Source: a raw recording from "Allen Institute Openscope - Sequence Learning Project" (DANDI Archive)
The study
Head-fixed mice on a running wheel passively watch three 2 s greyscale natural movie clips (A, B, C) while two-photon microscopy images four visual cortical areas at two depths each. Random-order sessions come before and after training on a fixed A-B-C sequence, to ask whether cortical neurons come to predict it.

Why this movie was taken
One of many recordings, not chosen for what it shows; a random-order session with no earlier training on record, 9 min in. Awake male mouse 703100, 133 days old, Cux2-CreERT2;Camk2a-tTA;Ai93; posteromedial visual cortex (PM), 173 µm deep. GCaMP6f in upper-layer excitatory neurons brightens when a cell fires. Left: fluorescence, fixed contrast. Right: same field as dF/F against each pixel's clip median, 0% black to +77% white; flickering speckle is noise. 142 frames, about 0.42 s apart, 0-59.26 s; 1.19 µm per pixel. Four raw frames are averaged per frame, and the images smoothed, so brief events are blurred; motion-corrected by the authors, no bleaching correction. Stimuli change every 2 s (from 0.8 s: C, A, grey, B, A, grey, A, C, grey...); grey runs unbroken 36.8-42.8 s. Mean running speed 19-40 cm/s throughout.

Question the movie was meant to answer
Which cells, if any, change in brightness, when, and does this relate to the clips, grey screen or running?

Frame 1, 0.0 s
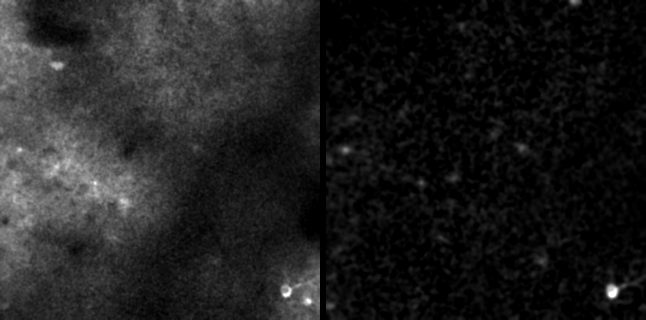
This is a patch of upper layer 2/3 in area PM, a higher visual area, where Cux2-lineage pyramidal neurons carry GCaMP6f. Spikes open voltage-gated calcium channels, calcium binds the sensor, and the cell brightens within tens of milliseconds, then fades over several hundred as calcium is cleared. The diffuse glow is neuropil, the packed dendrites and axons of many labelled cells; the dark patches without texture are probably blood vessels, or the shadows of vessels above. With no earlier training on record, responses here should reflect the clips, running or spontaneous activity rather than a learned A-B-C order.

At this moment the population is mostly quiet, with one clear exception. A neuron near the field's corner is well above its own median, and its calcium rise extends into a thin process, probably a dendrite, as expected if the cell has just fired. Its resting outline is a ring because GCaMP stays out of the nucleus. Its bright neighbour shows no rise now, so for the moment that brightness is baseline, perhaps from high expression or sustained calcium. A few other small spots are weakly raised, in the bright neuropil and at the far edge. Clip B has been on for 1.2 s, so a feature in B may be driving these cells, but one showing cannot separate that from spontaneous or running-related firing.

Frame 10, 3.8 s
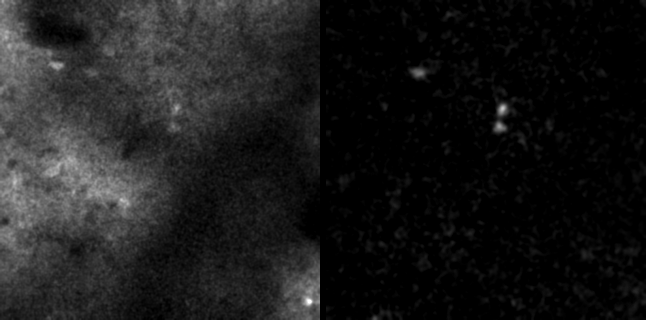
Activity passes between small sets of neurons rather than sweeping the whole population. At 0.4 s, 1.6 s into clip B, the corner neuron is joined by at least two strongly active cells in the bright neuropil and several weaker ones. All have fallen steeply by 0.8 s, as C begins, and the corner neuron's ring and process are lost in the background by 2.5 s. That fits finished bursts, with calcium pumped out and the sensor unbinding.

During C, a few scattered cells brighten at 1.3 s. One, between the vessel patch and mid-field, rises to a strong peak at 1.7 s and is back at baseline by 2.5 s, so it probably fired a short burst; by then two weaker cells have replaced it. Around the switch to clip A, at 2.9 s, a cell at the edge of the field saturates. A mid-field neuron follows at 3.4 s and is joined at 3.8 s by a close neighbour, while another cell brightens near the vessel patch. The pair may share input, or could be parts of one cell.

Each clip has so far been followed by its own succession of cells, which could reflect its changing features, but one showing of each cannot exclude spontaneous firing. The corner neuron's bright neighbour stays bright, so its baseline is steady here.

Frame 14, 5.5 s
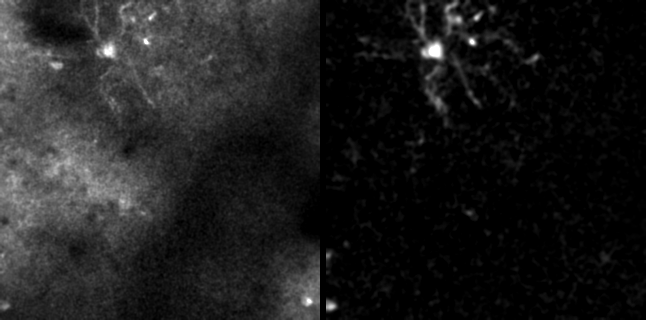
A single pyramidal neuron near the large dark vessel patch now fires hard, giving the strongest response so far. Its dendrites emerge at 5.0 s with only a moderate somatic rise; by 5.5 s the soma is intense and branches radiate around it. Spikes spreading back into the dendrites would open calcium channels there and reveal the arbor; in slices, single back-propagating spikes evoke such calcium entry in many, though not all, branches of layer 2/3 cells (PMC8979587). Most of the small bright spots nearby brighten along with the soma, so they are probably its own dendrites. One is brightest at 5.0 s, while the soma is still dim: it may be a local dendritic event or part of another cell. The surrounding tissue is unchanged, so a shift in depth is unlikely.

Before this, the earlier pair fades together by 4.2 s, consistent with shared input or one cell. A ring-shaped neuron then rises at 4.2-4.6 s, late in clip A, joined by two weaker ones, and all have largely faded by 5.0 s.

The burst follows the A-to-grey switch at 4.8 s, so it could be an offset response, but one instance cannot exclude spontaneous firing. Small sites at the field's edge also rise.

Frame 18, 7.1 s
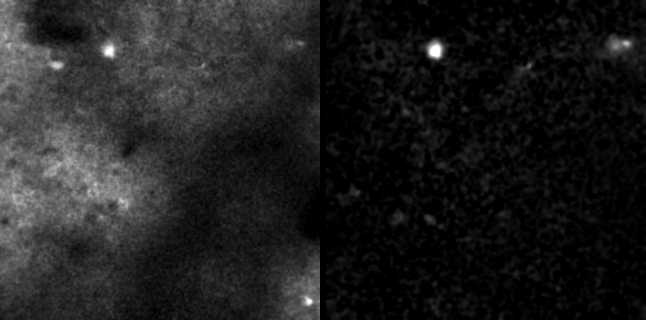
The neuron near the vessel patch is winding down, and its compartments clear calcium at different rates. The dendritic arbor is still bright at 5.9 s, faint by 6.3 s and lost in the noise by 6.7 s, while the soma is still intense at 7.1 s. Thin dendrites have a high surface-to-volume ratio, so pumps can empty them quickly; the larger soma clears slowly. A few further spikes could also prolong its signal, and display saturation hides the early part of any decline. The small nearby spots fade along with the arbor, which favours them being its own dendrites.

Another cell rises at 5.9 s during grey, peaks around 6.3-6.7 s and has nearly faded by 7.1 s, so activity does not require a clip. By 6.7 s a cell at the far edge brightens with a long, thin process, which quickly dims while the cell stays raised. Clip B starts at 6.8 s, too close to tell whether it contributed. Most neurons remain quiet despite continuous running, so locomotion alone does not drive them all.

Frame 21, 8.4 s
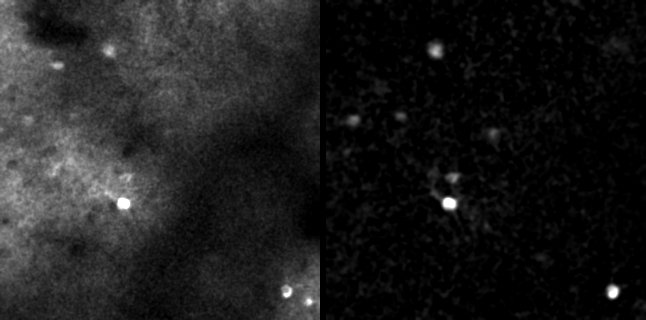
During the second half of clip B, the cells that fired in the previous B fire again, in the same order. The corner neuron is bright by 8.0 s, 1.2 s into B, its cytoplasm a ring and its thin process briefly lit, just as it was 1.2 s into B at 0.0 s. The process fades by 8.4 s while the soma stays high, the same order of clearance seen in the vessel-side neuron. Its neighbour holds steady. By 8.4 s, 1.6 s into B, a neuron in the bright neuropil has jumped from near baseline to saturation within one frame, with a short process visible; it also saturated 1.6 s into the previous B. A weaker structure beside it and several faint sites rise with it, again matching the earlier showing.

These matches in place and time make it likely that features in B drive the cells, with the later ones following as the images change, although two showings are few.

The far-edge cell fades. The vessel-side soma declines gradually and is still raised about 3 s after its peak. That is slow for GCaMP6f, so continued spiking now seems likelier than slow clearance alone.

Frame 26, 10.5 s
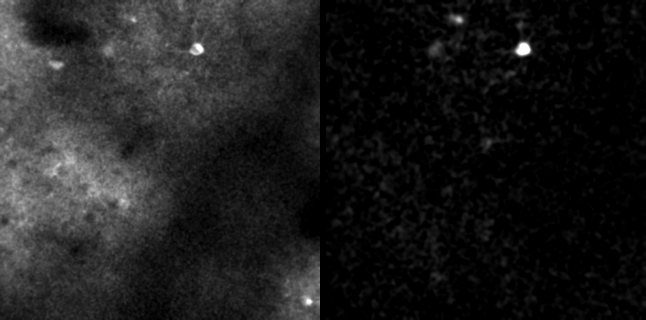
As clip A returns, the cells that fired in its first showing fire again in the same succession. The corner cell and the cell in the bright neuropil fall as B ends and are near baseline by 9.2 s, as expected for GCaMP6f once spiking stops. The edge cell then rises at 8.8-9.2 s, within the first half second of A. At 9.7 s, 0.9 s into A, the mid-field pair rises together at the same places as at 3.8 s, so it is the same pair. By 10.5 s, 1.7 s into A, the ring-shaped neuron is saturated with thin processes, probably dendrites, faintly lit. It too fired late in the first A, more weakly. A small site near the vessel-side soma brightens with it.

Three cells repeating three different latencies is hard to explain by chance, so PM neurons here probably respond to successive features within A. Most of the population stays silent, so each moment of the clip recruits only a few cells.

The neuropil cell rises weakly again at 9.7 s, perhaps from a few spikes. The vessel-side soma is still faintly raised 5 s after its peak, so it is probably still firing at a low rate, though slower calcium clearance in that cell remains possible.

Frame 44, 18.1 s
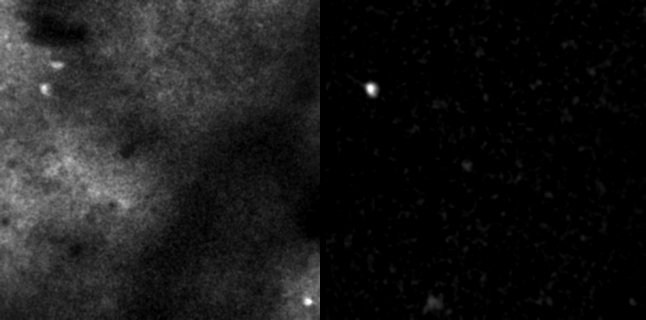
Two clips return, and their cells return with them. In the third A, the edge cell saturates at 13.0 s, the mid-field neuron fires at 13.4 s, and the ring-shaped neuron rises at 14.3-14.7 s with two weaker partners, again about 0.2, 0.6 and 1.5 s or more into the clip. In C, the neuron between the vessel patch and mid-field peaks at 15.6 s, 0.8 s into the clip, as it did in the first C. Repeats of this kind point to visual drive by particular moments in each clip, not chance.

The corner neuron's bright neighbour, steady until now, begins to rise at 11.3 s and is saturated at 11.8 s, in grey, with its dendrites lit. Its high baseline therefore does not mean it is silent or unhealthy. The dendrites have largely faded by 13.0 s, but the soma stays high through A and nears baseline only around 17 s, probably reflecting continued spiking or slow clearance. The corner neuron itself is silent, as expected without B.

A neuron near the vessel patch is raised at 12.6-13.0 s, late in one grey screen and just after, and strongest at 18.1 s in the next. It stays at baseline through most of A and C, so it may prefer grey. It lies apart from the soma that burst at 5.5 s and is a different cell. Other activations are brief, including weak sites around C's end.

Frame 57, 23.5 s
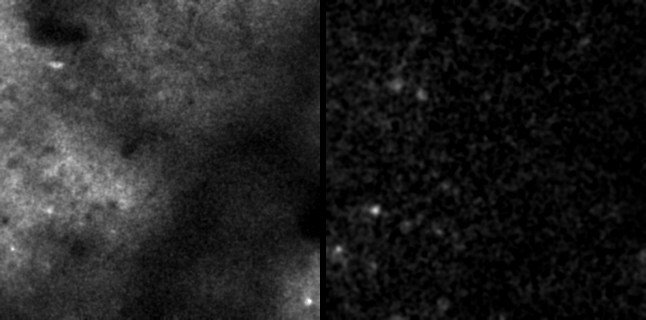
Clip A plays twice in a row, and the same succession of neurons fires in each showing. The grey-active neuron near the vessel patch falls from saturation at 18.1 s to barely raised at 18.9 s, as A begins. The edge cell then saturates at 18.9 s and again at 21.0 s, just after each A onset. The mid-field neuron fires at 19.3-19.8 s and, more weakly, at 21.4 s. Late in the first A, at 20.6 s, the ring-shaped neuron saturates together with several weaker cells in the tissue between it and mid-field. The group fades by 21.9 s, and the ring-shaped neuron and part of the group fire again at 22.3-22.7 s, late in the second A.

Because cells with different latencies repeat in order, and the ring-shaped neuron has now fired late in all five A clips, this joint firing is best explained by shared visual drive. A brief depth shift would not keep such a schedule. The size of each response varies from showing to showing, as expected when few spikes are fired and brain state changes.

By 23.5 s, 0.7 s into C, the group is silent. The neuron that fired early in both previous C clips is raised, more weakly than before, with a neighbour beside it and small sites in and around the bright neuropil.

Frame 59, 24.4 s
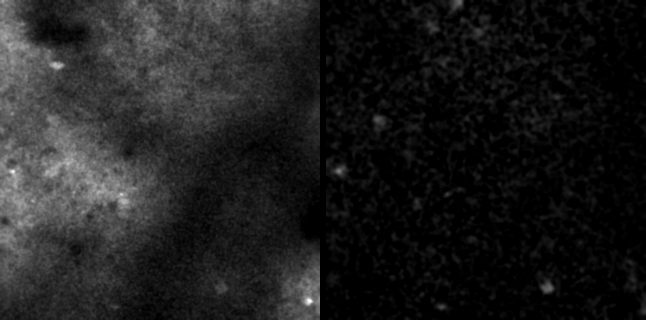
The population returns to sparse, weak firing, and the active set turns over within clip C. Most small sites lit in and around the bright neuropil at 23.5 s, including the strongest, are gone by 24.0 s. They look smaller than somata and fade within a frame, so they are probably dendrites cut in cross-section, which clear calcium fast. A broader spot nearer the vessel patch persists at 24.0 s and is lost by 24.4 s. A site beside the vessel patch is active mainly at 24.0 s, 1.2 s into C; the same place was raised 0.9-1.3 s into the first C.

By 24.4 s, 1.6 s into C, a soma-sized neuron in the dim tissue has risen, its rounded body now visible above its surroundings, along with a site at the field's edge and a weaker cell nearby. The cells that fire late in A have not reactivated.

No switch falls inside this interval, so changing features within C are the likeliest cause of the turnover where a cell repeats its earlier timing. The dim-tissue neuron did not clearly fire in the two earlier C clips, so for that cell spontaneous firing is equally possible.

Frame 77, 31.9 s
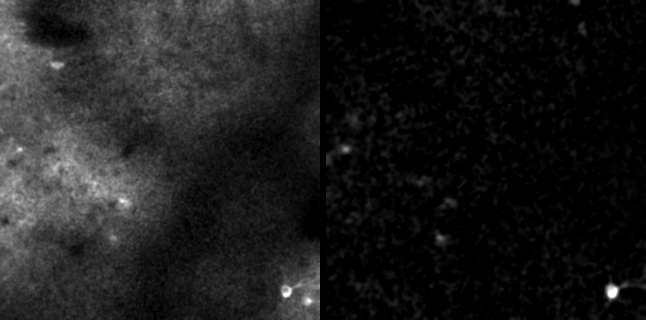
The corner neuron fires twice here, once in each of the two B clips, so it has now fired in every B and in no other stimulus. Its soma saturates at 28.2 s with its thin process lit, is back at baseline by 29.4 s, and saturates again at 31.9 s. These bursts come 1.4 and 1.1 s into B, against 1.2 s in both earlier showings. A weaker site in the bright neuropil rises with it each time, which suggests shared visual drive. The strong neuropil cell that usually follows stays silent in the B at 26.8 s, so not every cell responds on every showing. The bright neighbour stays steady, which argues against a depth shift.

Beside the vessel patch, a neuron bright at rest fires by 25.6 s, during grey, with a fine process visible, and is nearly at baseline by 26.9 s, so it clears calcium quickly.

In C, about six scattered cells are active together at 29.4 s, 0.6 s into the clip, including one that also fired early in the first C. At 29.8 s the neuron between the vessel patch and mid-field peaks, as in all three earlier C clips. A cell between the vessel patch and the bright neuropil peaks at 30.7 s, late in C, as it did weakly at 2.5 s. So C, too, recruits cells in a repeated order.

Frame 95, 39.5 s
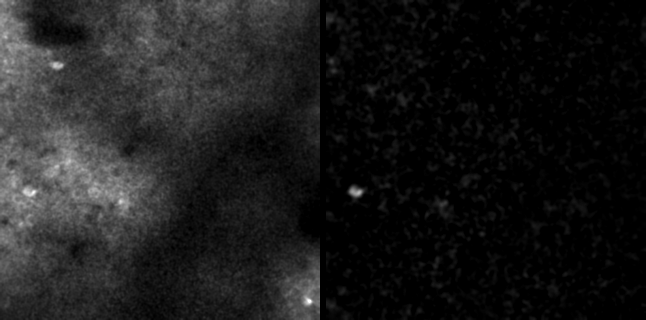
Two B clips follow each other, and the same neurons fire late in both. The corner neuron and the cell in the bright neuropil are both saturated at 32.4 s, fall by 33.2-33.6 s, and saturate again at 34.0-34.5 s, along with at least four weaker cells that also fired late in earlier B clips. All this supports a drive by B's content: the corner neuron has fired in two successive stimuli because B was shown twice. Its bright neighbour stays steady.

In C, a cell nearer mid-field peaks at 35.3 s and the neuron between the vessel patch and mid-field at 35.7 s, 0.5 and 0.9 s into the clip, as in earlier showings.

Unbroken grey then brings a different set into play. The neuron near the vessel patch that fired in an earlier grey screen saturates at 37.4 s, 0.6 s after the switch, and decays over the next second. The crescent-shaped neuron in the neuropil is raised at 37.0 s, close to baseline at 38.2 s and bright again from 39.1 s. All clear bouts of both cells have so far begun in grey, so they may be suppressed by the clips' patterns or excited by their absence; running continues throughout and could add drive. The corner cell is silent in grey.

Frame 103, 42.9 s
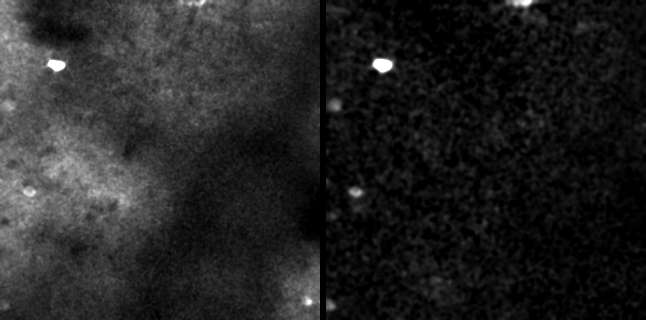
Strong firing continues through the unbroken grey, in cells that have fired mainly when no clip is shown. The neuron beside the vessel patch rises faintly at 40.8 s, is near baseline at 41.2 s, then saturates at 41.6 s with its dendrites lit, one long thin branch running past the vessel patch. This is probably a burst whose spikes spread back into the dendrites. By 42.4 s most of the arbor has faded, and by 42.9 s only the soma remains bright, repeating the clearance order seen earlier in another cell. Its earlier burst, at 25.6 s, also came in grey.

The crescent-shaped neuron peaks around 40.3-40.8 s, dips at 41.6 s and rises again at 42.0-42.4 s, so it fires in repeated bouts.

At 42.9 s, in the frame that follows the switch from grey to A, the edge cell saturates after staying silent all through grey. It has done so at every A onset, which makes this a visual response. The neuropil brightens diffusely at the same moment, by about a tenth, after only a slight drift upwards since 42.0 s. Many inputs are probably driven together when a patterned clip replaces a blank screen; in mouse V1, neuropil gives more reliable visual responses than single cells (PMC5519560). The darkest vessel patch barely changes, so stray screen light is an unlikely cause.

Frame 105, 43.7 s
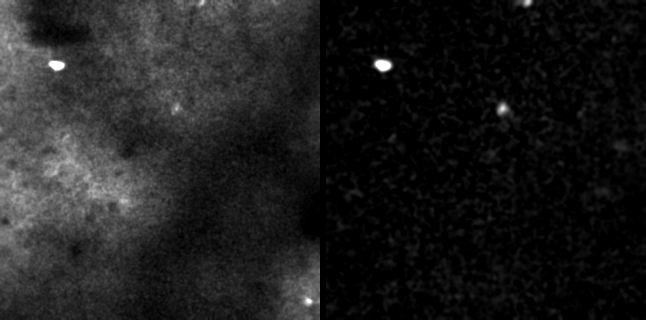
The return of clip A at 42.8 s, after 6 s of grey, silences the cells that were active in grey and restarts A's own succession. The crescent-shaped neuron fades through 43.3 s and is at baseline by 43.7 s, as does a weaker site at the nearest edge. All of the crescent cell's bouts have begun in grey, so the clip may be suppressing it, although one switch cannot show that the firing would have continued otherwise.

The edge cell that fires at A onset is still strong at 43.3 s and has shrunk by 43.7 s. The mid-field neuron is barely raised at 43.3 s and clear at 43.7 s, 0.9 s into the clip. It has now fired 0.5-1.0 s into all six A clips, so this is a visual response that survives a long blank. Both cells are sparse exceptions, as most neurons stay quiet.

The vessel-side soma stays saturated 2 s after its burst, its arbor already dark. This suggests continued spiking, though saturation hides any early decline. The diffuse neuropil rise subsides within a second while the clip continues, as expected of a brief response to the onset.

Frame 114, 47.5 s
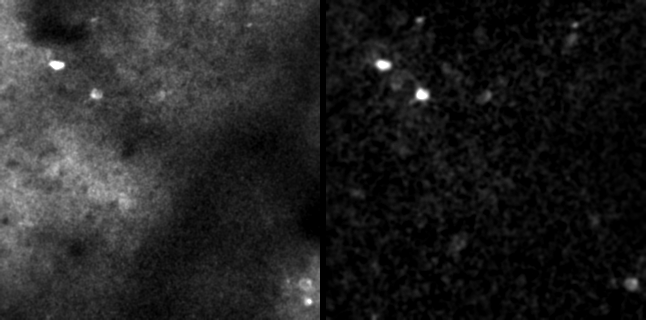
The neuron beside the vessel patch is still firing, in bouts rather than as one burst with a slow tail. Its soma dims from saturation at 43.7 s to a low plateau at 45.4-46.2 s, then is back at saturation by 46.7-47.1 s. Slow clearance cannot produce that second rise, so new spikes must have; the plateau probably reflects low-rate firing. The rebound starts as grey ends, around the switch to C at 46.8 s, and its slight beginnings at 45.8-46.2 s precede the switch, so the clip did not start it.

Elsewhere, clip A finishes as before: the ring-shaped neuron and its late partners fire at 44.6 s, 1.8 s into A. They are gone early in grey, and by 46.2 s the field is nearly silent. With C, the neuron between the vessel patch and mid-field saturates at 47.5 s, 0.7 s into the clip as in every earlier C, joined by weaker cells that have also fired early in C. A ring also appears beside the corner neuron's place. It is a different, larger cell; the corner neuron is dark, as expected outside B. The neuropil brightens from 47.1 s and is about a tenth above its median at 47.5 s, another clip-onset rise after grey, probably from shared visual input.

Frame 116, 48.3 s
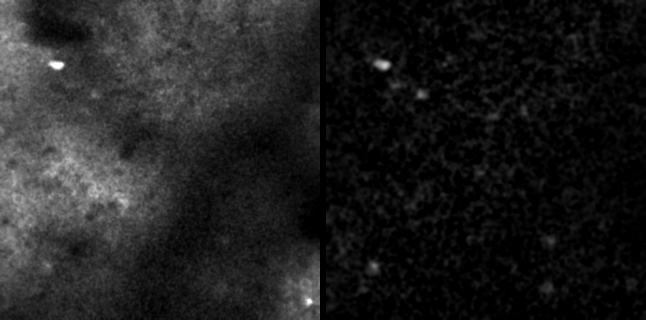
The cells driven early in clip C stop firing while the clip continues, so each responds to a brief part of it. The neuron between the vessel patch and mid-field stays strong at 47.9 s, then falls to weakly raised by 48.3 s, as expected for GCaMP6f once spiking stops. It followed the same course in earlier C clips. The vessel-side soma declines more gradually and is still clearly raised, probably because a few spikes continue, though display saturation hides where each fall began. A weak cell between them fades too.

The ring beside the corner neuron's place is gone by 47.9 s. It has not been clearly active in earlier C clips, so its cause is unknown. The diffuse neuropil rise has eased but remains above its usual level, as in the previous C with grey before it. It seems to last longer in C than in A.

By 48.3 s, 1.5 s into C, a neuron beyond the bright neuropil and two faint sites in the dim tissue have risen. One of these lies where the dim-tissue neuron rose 1.6 s into an earlier C, so the turnover of active cells again follows the clip, at least in part.

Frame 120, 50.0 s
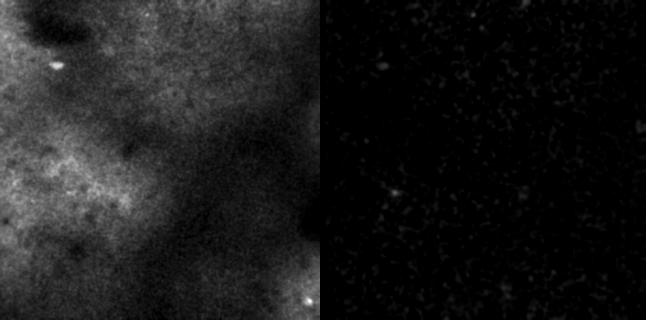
As C gives way to A at 48.8 s, the last C cell hands over to the first A cells. A neuron between the vessel patch and the bright neuropil is strong at 48.8 s and at baseline by 49.2 s. It has also fired at the very end of earlier C clips, so this is probably a late response to C and not to the switch. The edge cell then saturates at 49.2 s and has almost vanished by 49.6 s. It has done this near the onset of every A, so the brief event is a visual response, without need of tissue movement. A moderate site near the vessel patch is lit with it, as it was at 9.2 s. The mid-field neuron follows at 49.6 s, 0.8 s into A, but weakly this time, so response size varies even when timing holds.

The vessel-side soma fades steadily and is barely raised at 50.0 s, so its second bout has ended, probably with spiking tapering off.

From 49.6 s the neuropil darkens diffusely, as it did about a second into the previous A. That repeat links the fall to the clip, perhaps through weaker drive or more inhibition, better than to a chance change in arousal.

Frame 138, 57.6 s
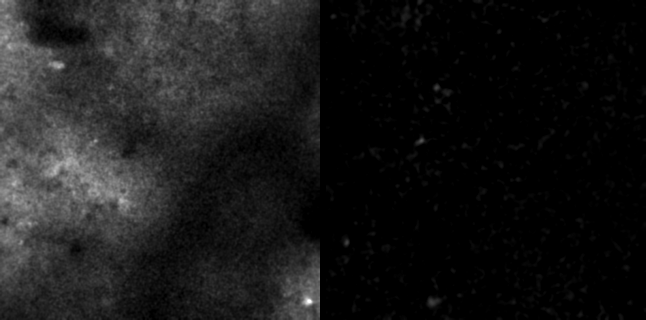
The clips keep recruiting their own cells, with grey-preferring neurons between them. The ring-shaped neuron fires at 50.4 s, late in A. In the grey that follows, the cell at the far edge rises at 51.3 s and is strong by 51.7 s, with a broader lobe beside it. The small site is nearly lost by 53.8 s while the broader glow lingers, which suggests a fast-clearing dendrite beside a larger, slightly out-of-focus soma, though two cells are possible. It last rose at the end of another grey screen. At 52.5 s the crescent-shaped neuron is strong and the vessel-side soma modestly raised, both also in grey, as for their earlier bouts.

The next A brings the edge cell at 53.0 s, the mid-field neuron at 53.4-53.8 s, and the ring-shaped neuron with its late partners at 54.6 s. The corner neuron's bright neighbour also bursts, peaking at 53.4 s, its second clear burst and in no fixed relation to one stimulus. In C, the neuron between the vessel patch and mid-field fires at 55.5 s, 0.7 s into the clip, with several weaker C cells at 55.9 s. So the switches do still recruit these cells.

From 57.2 s, in grey, only small weak sites remain and the neuropil is dim, although running continues.

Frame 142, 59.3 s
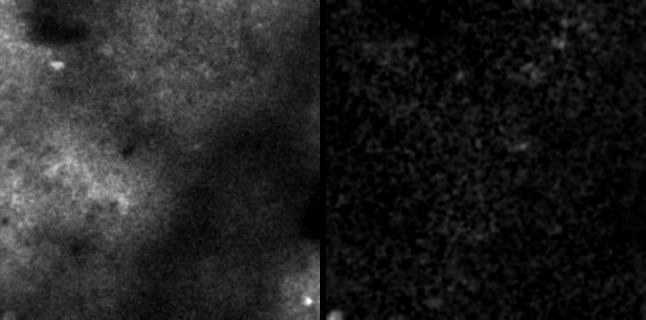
Grey-period activity stays weak, and the start of clip B brings back cells that fire early in B. The small sites lit at 57.6 s, probably dendrites or weakly firing cells, are gone by 58.0 s, and a spot at the field's edge appears only then. Another edge site, raised at 57.6 s, is raised again at 58.8 s, probably a brief repeat of a few spikes.

A pair of adjacent sites across the tissue from the vessel patch rises in the frame labelled 58.8 s, as B begins, and is still raised at 59.3 s. One or both have been raised just after the onset of most earlier B clips, so this is probably a visual response. At 59.3 s, 0.5 s into B, another cell near them and a weak one nearer mid-field join, both also seen 0.5-0.9 s into earlier B clips. A site in the field's corner beyond the bright neuropil rises abruptly too, but without such a consistent history. The recording ends before the moment, 1.1-1.4 s into B, at which the corner neuron has fired every time.

The neuropil recovers from 58.0 s, before the switch, then steps up to about a tenth above its median by 59.3 s. The early part, as in other grey screens, is a slow recovery that may reflect arousal, running or rebound; the later step fits clip onset. Over the minute, neurons fired sparsely, many of them locked to one moment of one clip.

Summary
In this awake, running mouse, layer 2/3 pyramidal neurons of PM fired sparsely, with the active set changing every second or less, but the changes followed the clips. Each clip drew out its own succession of cells at nearly fixed times. In A, an edge cell fired at onset, a mid-field neuron at 0.5-1.0 s and a ring-shaped neuron at 1.4-1.9 s. In B, the corner neuron fired at 1.1-1.4 s, usually followed by a cell in the bright neuropil. In C, a neuron between the vessel patch and mid-field fired at 0.5-1.0 s. A smaller set, including a crescent-shaped cell and one near the vessel patch, began its bouts in grey. The neuropil rose at many clip onsets and dipped in grey. Spikes admit calcium, which GCaMP6f reports until pumps clear it.

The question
Yes for the clips. The edge, mid-field and ring-shaped neurons responded in all eight A clips, the corner neuron in all five B clips that reached its moment, and the C neuron in all seven C clips, with none starting a comparable burst in another stimulus. About 60% of the sites that were active at all (83 of 138) carried clip-locked signals. The pattern of activity identified the stimulus in 29 of 29 showings, against at most 16 with shuffled labels. Grey also matters: the crescent-shaped neuron's bouts all began in grey, at 5.9, 12.2, 37.0, 39.1, 42.0, 46.7 and about 52 s. Some bursts, such as the one at 5.5 s, happened only once and cannot be assigned. Running did not explain activity: its 3 s means were uncorrelated with it (rho 0.05), but the mouse never stopped, so an overall effect of running cannot be tested. In a mouse that did not run, imaged in area AM, responses to clips also repeated, though more weakly. Without training, and in random order, nothing here bears on learned prediction; these are responses that training would start from.

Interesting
1. Cells tile the 2 s clips, so time within a clip can be read from which few neurons are active. Timing is steadier than size, and a cell can miss a showing: the neuropil cell was silent in the B at 26.8 s. That locking exists is near certain; which image features drive it is not, and needs receptive fields and eye position.

2. Some neurons prefer grey. They could be suppressed by the clips' patterns, excited by clip offset, or driven by running once visual drive is removed. Confidence in the preference is moderate, as they skip several grey screens; longer blanks in stationary and running periods would separate the causes.

3. Dendrites dimmed before somata in bursts at 5.5, 11.8 and 41.6 s, in three different cells. Their high surface-to-volume ratio probably speeds clearance, though continued low-rate spiking could prolong the somatic signal. The order is fairly certain, the cause is not; faster imaging with cell-attached recording would separate them.

4. High resting brightness does not mean silence. The corner neuron's bright neighbour burst at 11.8 and 53.4 s, and the resting-bright vessel-side cell at 25.6, 41.6 and 46.7 s. They may express more GCaMP or hold higher resting calcium; lifetime imaging or later histology could tell.

